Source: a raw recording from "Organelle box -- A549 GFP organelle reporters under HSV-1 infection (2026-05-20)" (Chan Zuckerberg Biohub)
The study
Live A549 human lung adenocarcinoma cells, each well carrying one of eight GFP-tagged organelle markers, are filmed uninfected or infected with mCherry-tagged herpes simplex virus 1 (HSV-1) at MOI 3 on a spinning-disk confocal.

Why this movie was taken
It is one of 16 infected fields (well C2) with the MAP4 marker; 9 uninfected fields (well D2) are the control. Fields of one well may overlap and are not independent replicates. Nobody chose it for what it shows. Four panels of one field: top left, GFP-MAP4 (microtubules), maximum projection that may not span the cells' whole depth; top right, label-free phase reconstructed from brightfield, one plane; bottom left, the virus's mCherry, which fills infected cells, one plane; bottom right, Hoechst (DNA), one plane. Eight frames, at 0, 3, 6, 9, 12, 15, 18 and 21 h after virus was added; cells can move, divide or detach unseen between frames. 0.349 µm per pixel. Fluorescence is reduced in size, with fixed contrast and gamma 0.7; the brightest parts can saturate. No correction for bleaching, drift or focus.

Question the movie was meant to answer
Do the microtubule marker, cell shape, nuclei and viral mCherry signal change over 21 h after virus is added, and if so when and in which cells?

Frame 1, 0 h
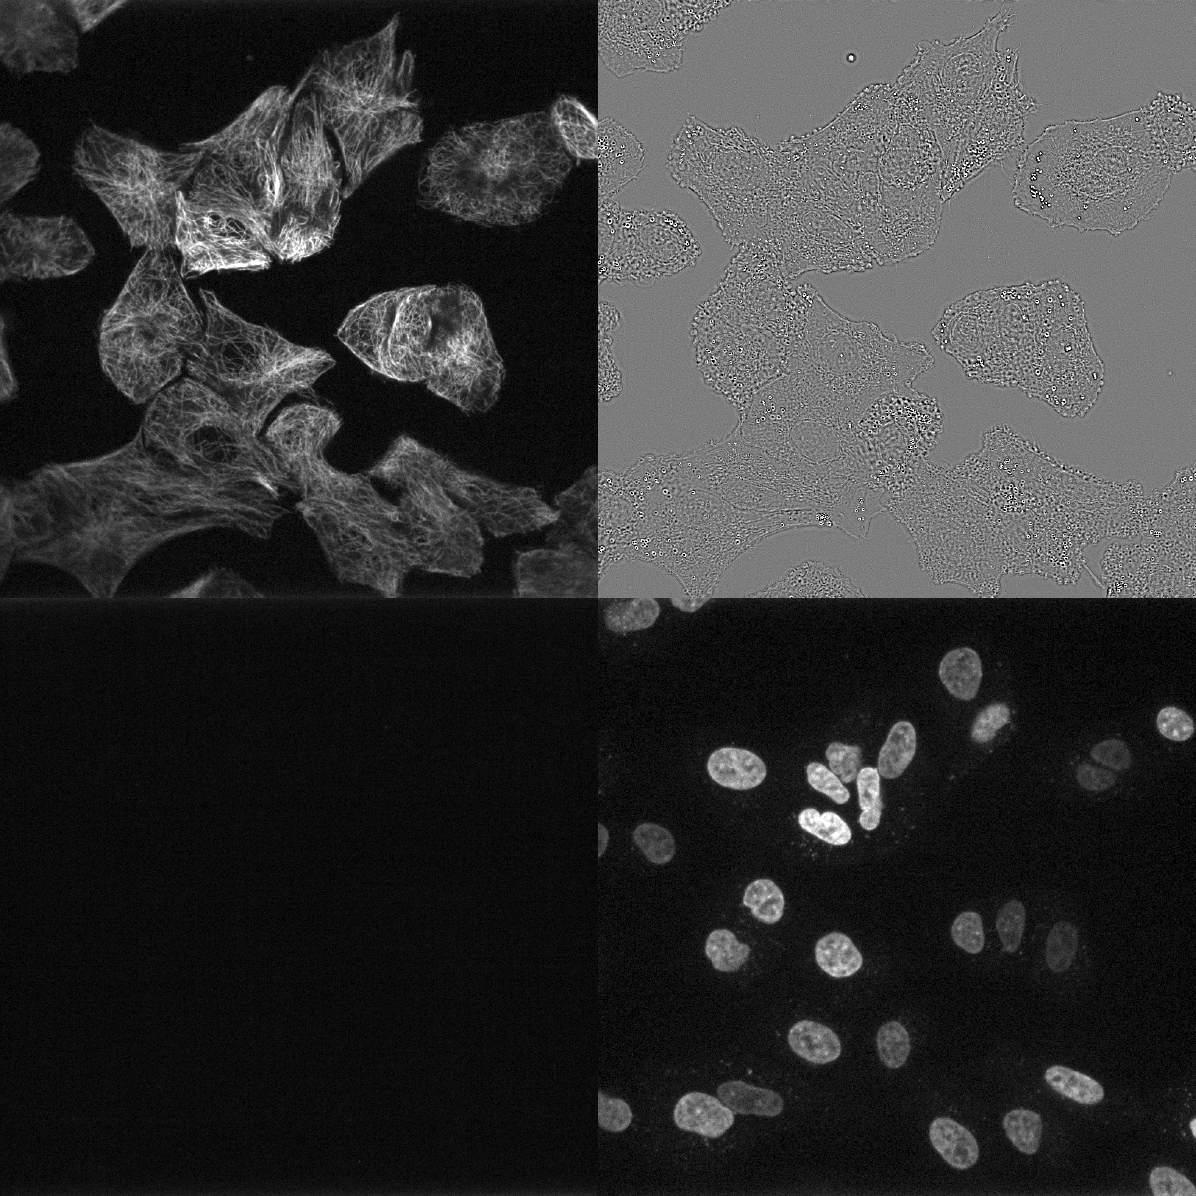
These A549 lung epithelial cells are in interphase, with intact microtubule arrays and no detectable viral gene expression yet. GFP-MAP4 binds along the microtubule lattice, so it outlines the tracks that carry organelles and help maintain cell shape. Here the filaments curve around unlabelled nuclei and run to the cell margins, and in a few cells, such as the broad one at upper right, they converge on a bright centre, probably the centrosomal region. Differences in brightness between neighbours probably reflect how much marker each cell expresses as well as cell thickness.

HSV-1 is known to exploit this network: incoming capsids travel on dynein toward the nucleus and release their DNA through nuclear pores, and viral genes are then transcribed there. The mCherry should therefore report viral expression rather than entry, and its absence now cannot tell us which cells have taken up virus. At MOI 3, random delivery would nominally reach about 95% of cells, with unequal doses.

The cells are well spread, in islands or alone, with phase showing thin, continuous margins. Hoechst shows mostly smooth, oval nuclei, a few indented, with mottled chromatin and no evident mitotic figures. The experiment now asks whether microtubules, shape and nuclei change as mCherry appears, and in what order.

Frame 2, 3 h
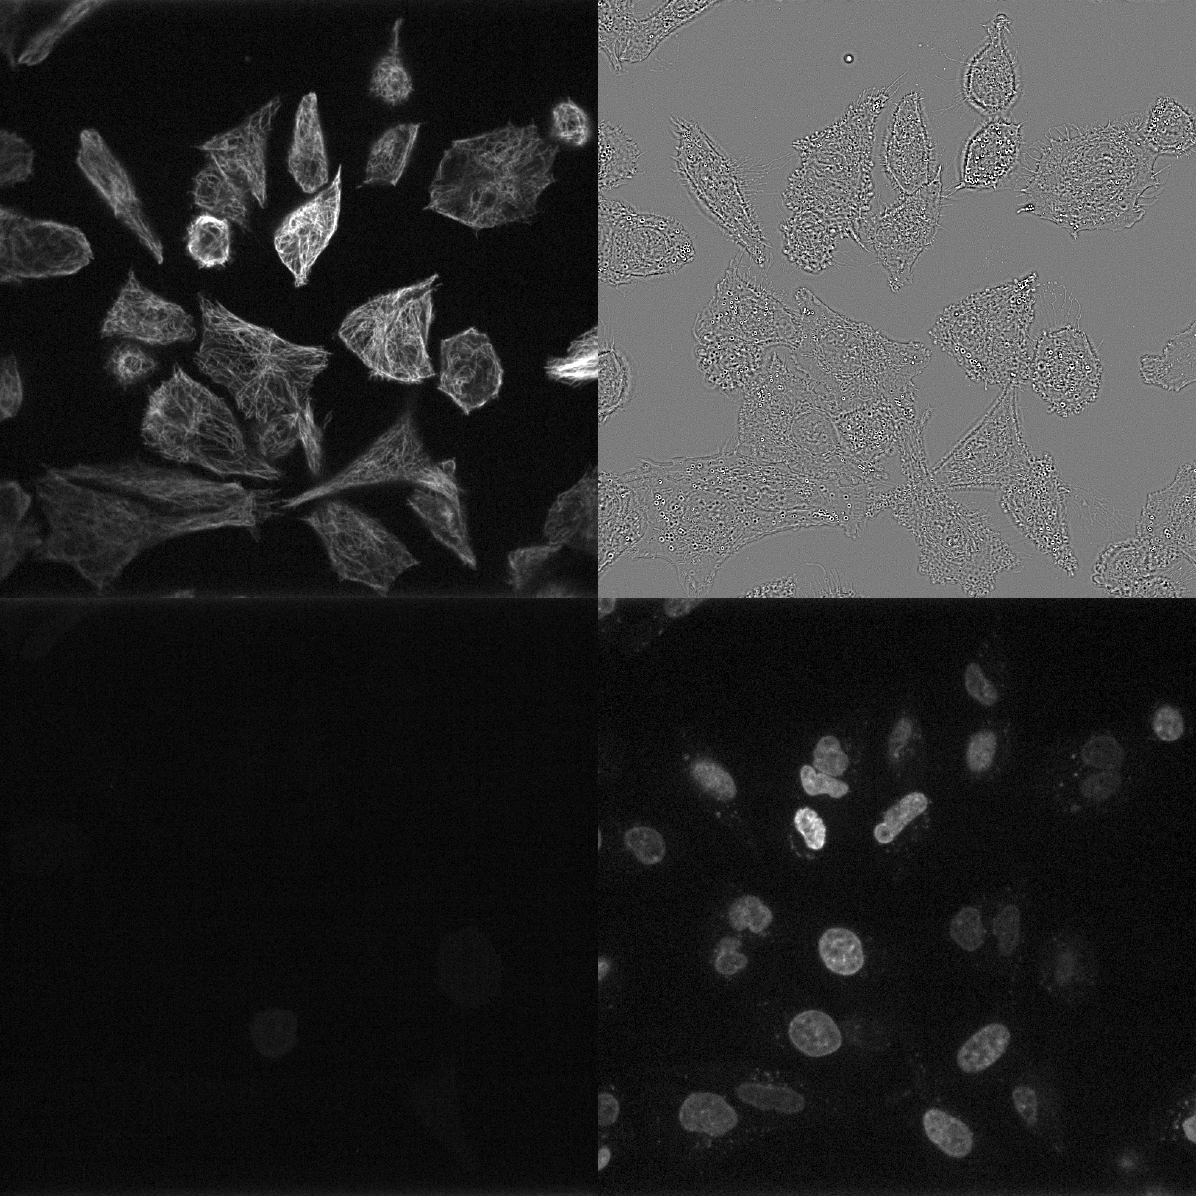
Many cells are pulling in their edges and letting go of their neighbours while their microtubules remain intact. The upper island has split into narrow, separate cells, and in phase fine retraction fibres trail over ground that some have just vacated. GFP-MAP4 still outlines filaments, now packed more closely or curving along shortened margins, so the array is probably being reshaped by contraction and weakened adhesion rather than dismantled. The response is uneven: the lower-left cells and the broad upper-right cell stay well spread, though the latter's rim is now spiky.

mCherry is just detectable in a few cells, most clearly the compact cell at the edge of the central island, consistent with early viral expression. Most contracted cells show none, so shape change precedes detectable reporter. Early viral proteins could act before mCherry accumulates and matures. Handling or illumination stress alone is less likely, because in three uninfected fields on the same schedule sheets and isolated cells stayed spread at 3 h; those fields were denser, however, so the comparison is not exact.

Several nuclei look smaller, indented or dimmer; defocus in thicker cells may explain some dimming.

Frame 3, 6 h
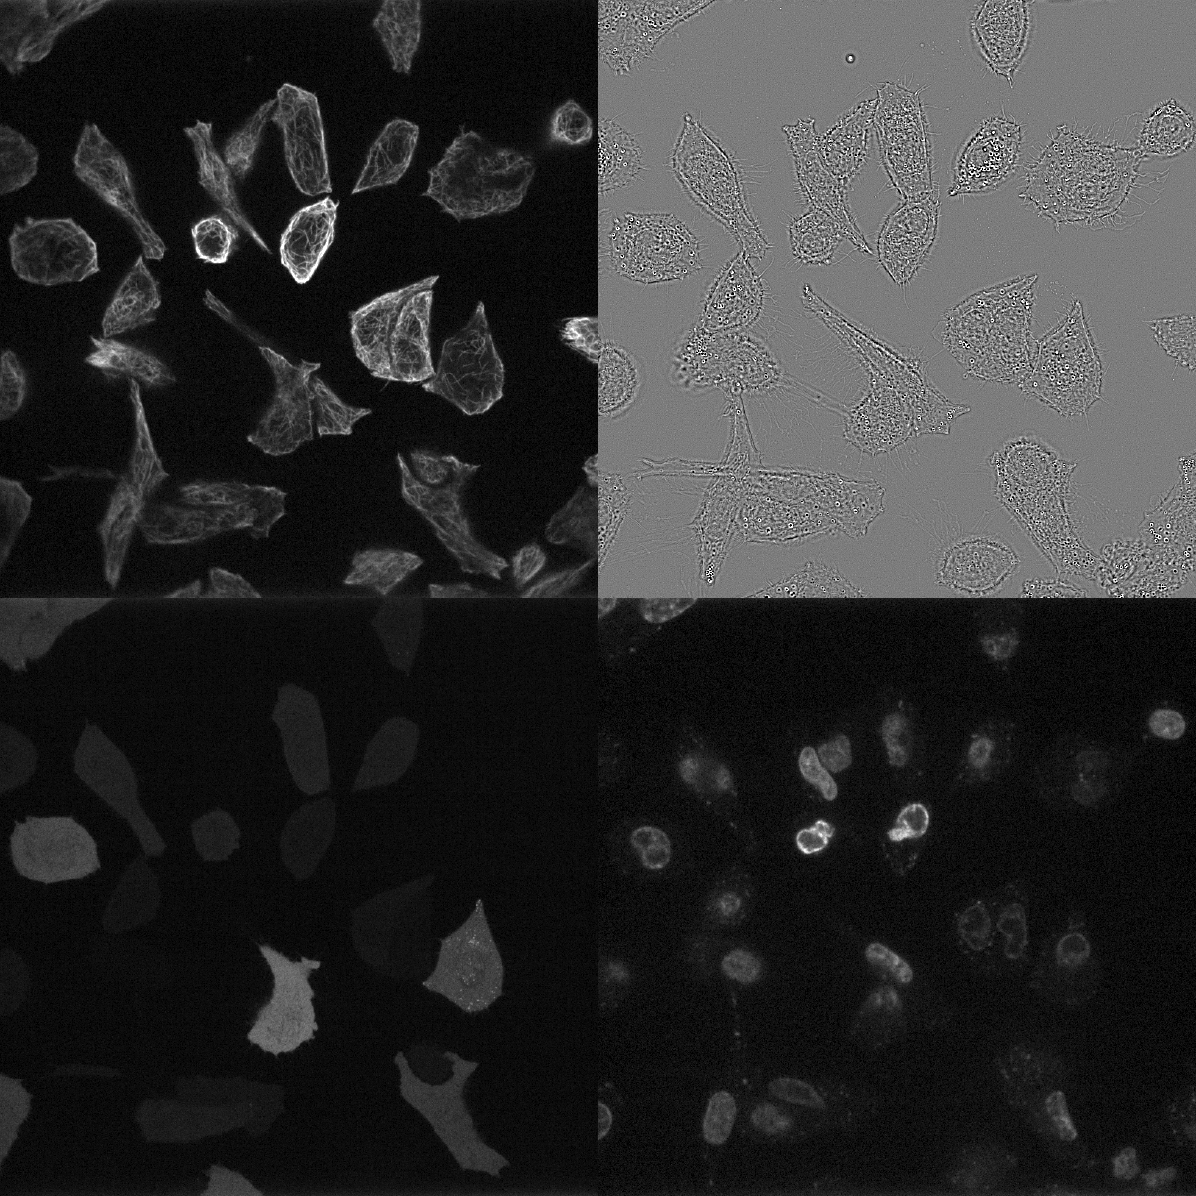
Viral gene expression is now under way in most cells, and their nuclei and microtubules are being reorganised with it. mCherry fills many cells at very different levels. The right-hand cell, barely labelled at 3 h, is now among the brightest, probably because viral dose and the start of expression differ between cells; in other HSV-1 infections onset varied by more than 3 h between cells (PMC5671993).

In several positive cells, bright or dim, Hoechst has cleared from the nuclear interior and forms a rim. HSV-1 replication compartments are known to push host chromatin outward this way (PMC6832731), so viral DNA replication has probably begun. Two mCherry-negative spindle-shaped cells of the upper island and the one at lower left keep more evenly filled nuclei.

GFP-MAP4 now marks sparse, curved filaments inside the bright right-hand cell, and rim bundles around an open centre in the compact upper cells, suggesting a loss of centrosomal focus. The negative spindle-shaped cells keep dense lengthwise arrays, but the broad negative upper-right cell has also thinned, so the match is imperfect. The previously well-spread lower-left cells have contracted too, including negative ones. Uninfected fields remain spread sheets at 6 h, so general imaging stress does not readily explain this; infection below the reporter's detection limit or signals from infected neighbours could.

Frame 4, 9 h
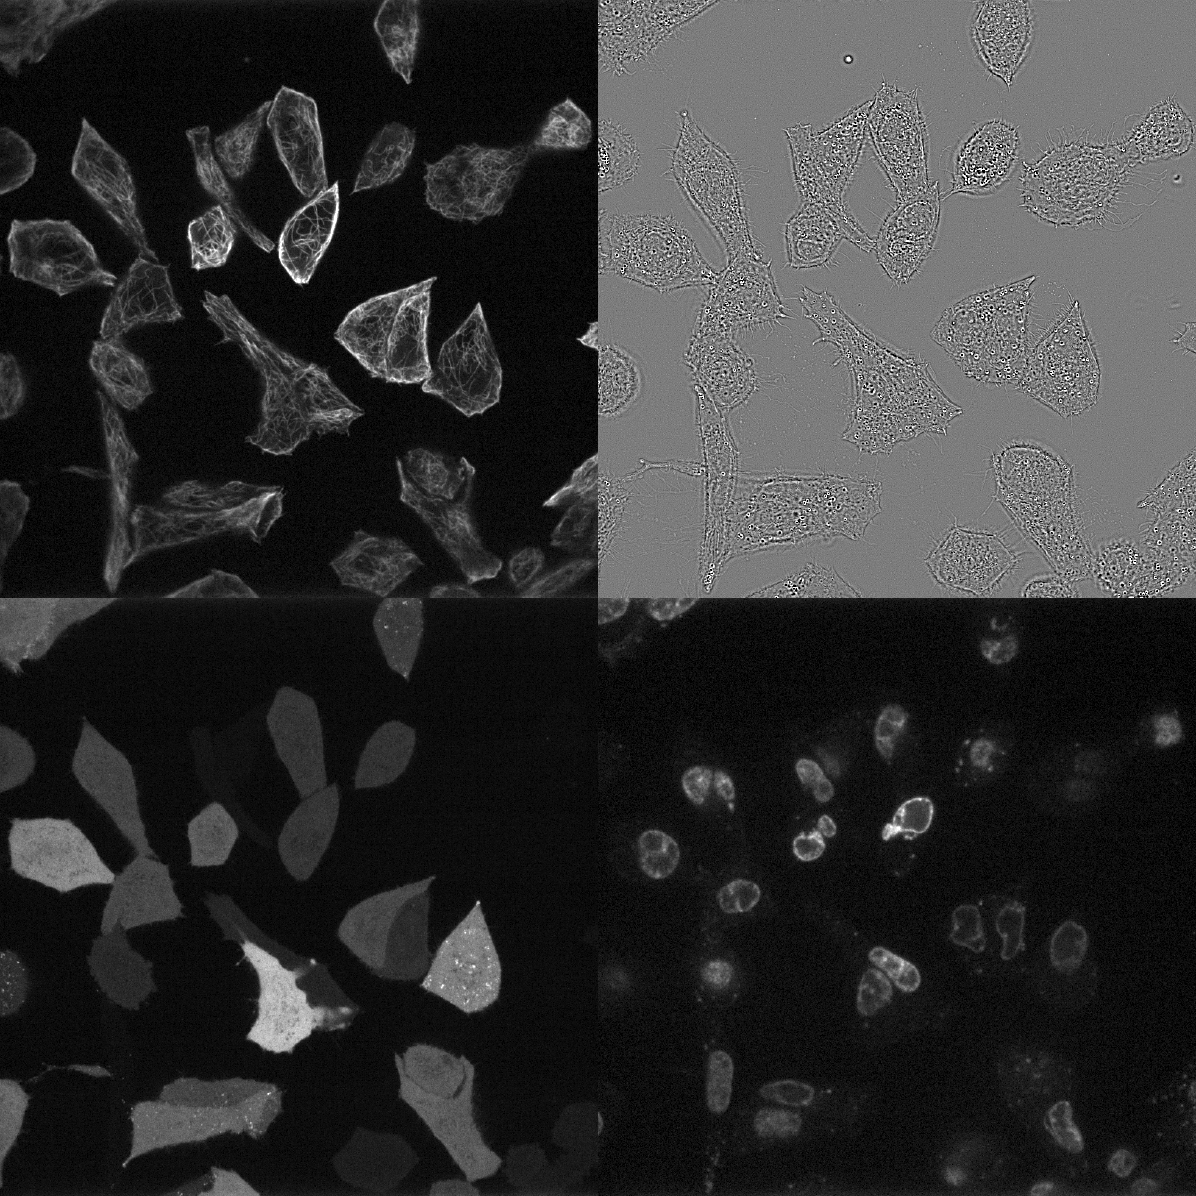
Infection is catching up in the slower cells while the leading cells keep accumulating viral product. The bright central-island cell's partner and the upper spindle-shaped cells, all mCherry-negative at 6 h, now express it faintly, so at least these were late rather than uninfected. The lower-left vertical spindle is later still: its mCherry has only just risen above the surrounding background, and its nucleus remains evenly filled. The brighter lower cell of the horizontal pair beside it also keeps a filled nucleus, so reporter can appear before chromatin visibly clears.

In the central pair, the nucleus that probably belongs to the late partner has gone from patchy to rimmed with sharply cleared compartments. Its first dim patches were there at 6 h, before its reporter was detectable, so the order is not the same in every cell. Similar cleared areas, some split by chromatin strands, now appear in more positive cells, consistent with growing replication compartments.

Microtubules are rearranged but not lost: many positive cells retain distinct, looping filaments and rim bundles. Contraction has not simply progressed, as several left-hand cells have flattened again, suggesting partly reversible adhesion changes. The still-negative upper-right cell has rounded further, so shape remains a poor proxy for reporter expression.

mCherry puncta have multiplied in the right-hand cell and appeared in a few others, possibly reporter in lysosomes or aggregates.

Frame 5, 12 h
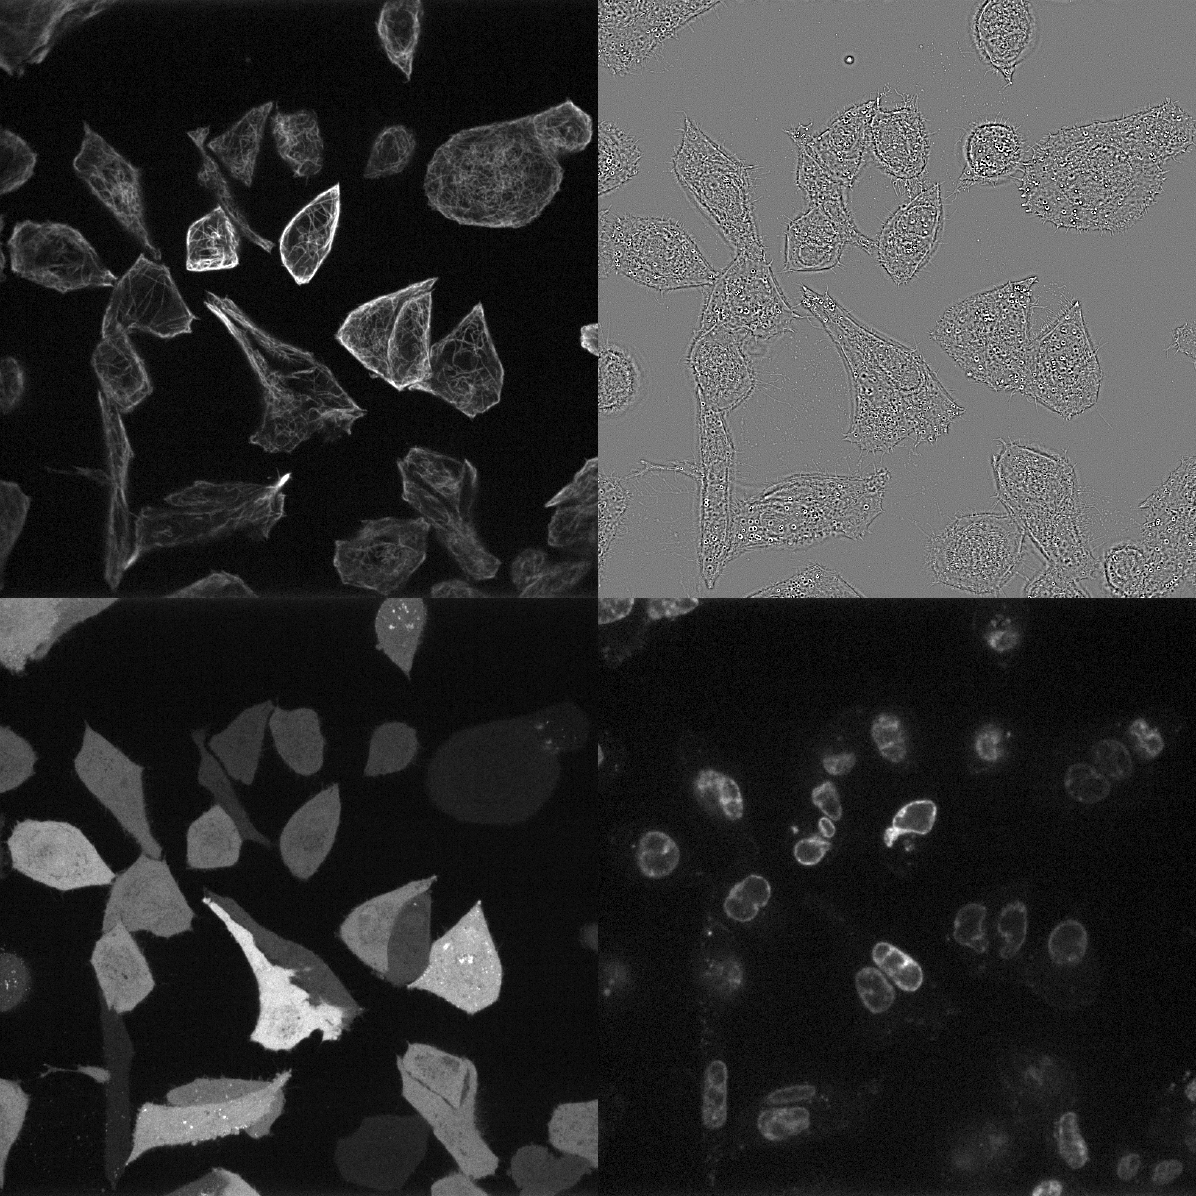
Viral expression has now reached almost every cell in view, including the last holdouts. The broad upper-right cell, negative at 9 h, now carries faint mCherry, and its two nuclei show thin chromatin rims. The vertical spindle at lower left, barely positive at 9 h, is several times brighter. The spindle's nucleus has changed in the same interval, from evenly filled to rimmed with cleared compartments, so here probable viral DNA replication becomes visible after the first reporter, as expected if expression leads replication. Late primary infection would explain these late cells, though by 12 h spread from neighbours is also possible.

The upper-right cell has flattened and broadened as it turned positive, its microtubules forming a dense, curving mesh without an obvious centre. Meanwhile the top cell of the upper island has shortened and its small neighbour to the right has rounded, so expression does not impose one shape. The compact island cell has thicker rim bundles, again reorganisation rather than loss.

In the right-hand cell, mCherry puncta have gathered into fewer, larger clusters, mainly near the centre, perhaps by inward transport or fusion; in the top cell they are larger but still scattered.

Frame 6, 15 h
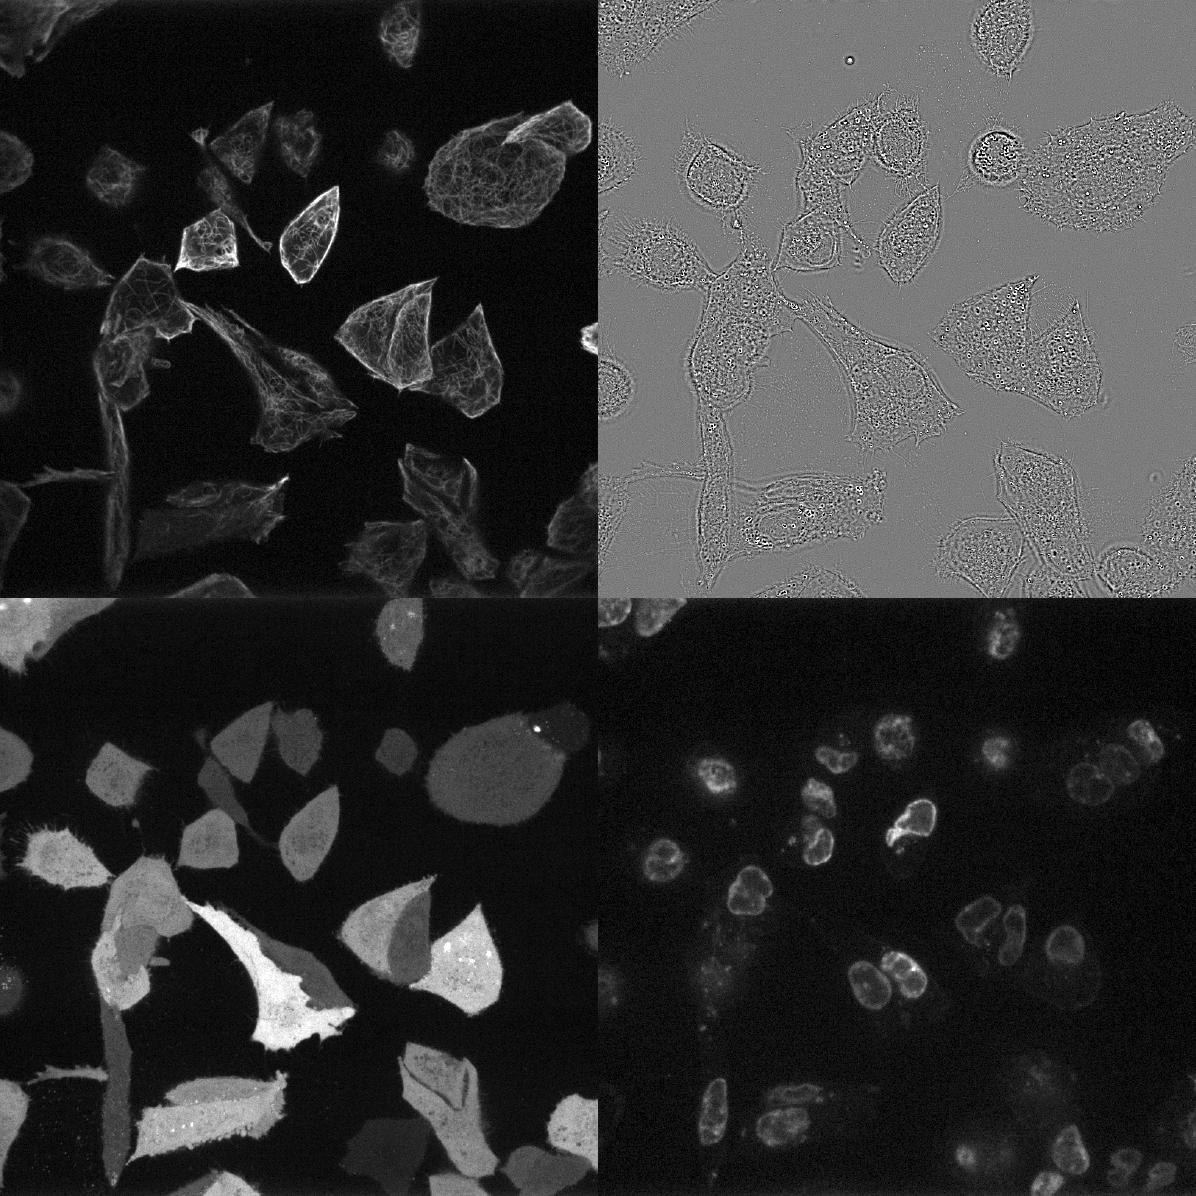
Some infected cells on the left are now losing their grip on the substrate, probably a late cytopathic effect, while their neighbours hold their shape. The upper-left spindle has pulled into a compact cell and withdrawn from the cell below it; the bright cell beneath has shrunk behind a fringe of retraction fibres. Their filaments have become dim and indistinct, perhaps partly because they are thicker and lie outside the sampled depth.

GFP-MAP4 has also faded in the broad lower-left cell, without comparable rounding and with mCherry still strong. Viral host shutoff, microtubule loss or defocus could each explain this; uniform bleaching could not, since the bright central pair keeps its looping filaments. The vertical pair on the left now overlaps more.

The broad upper-right cell's mCherry has risen clearly, confirming late expression, and it stays flat with a dense mesh. In the right-hand cell, mCherry puncta are scattered again, which weakens the idea of steady inward gathering.

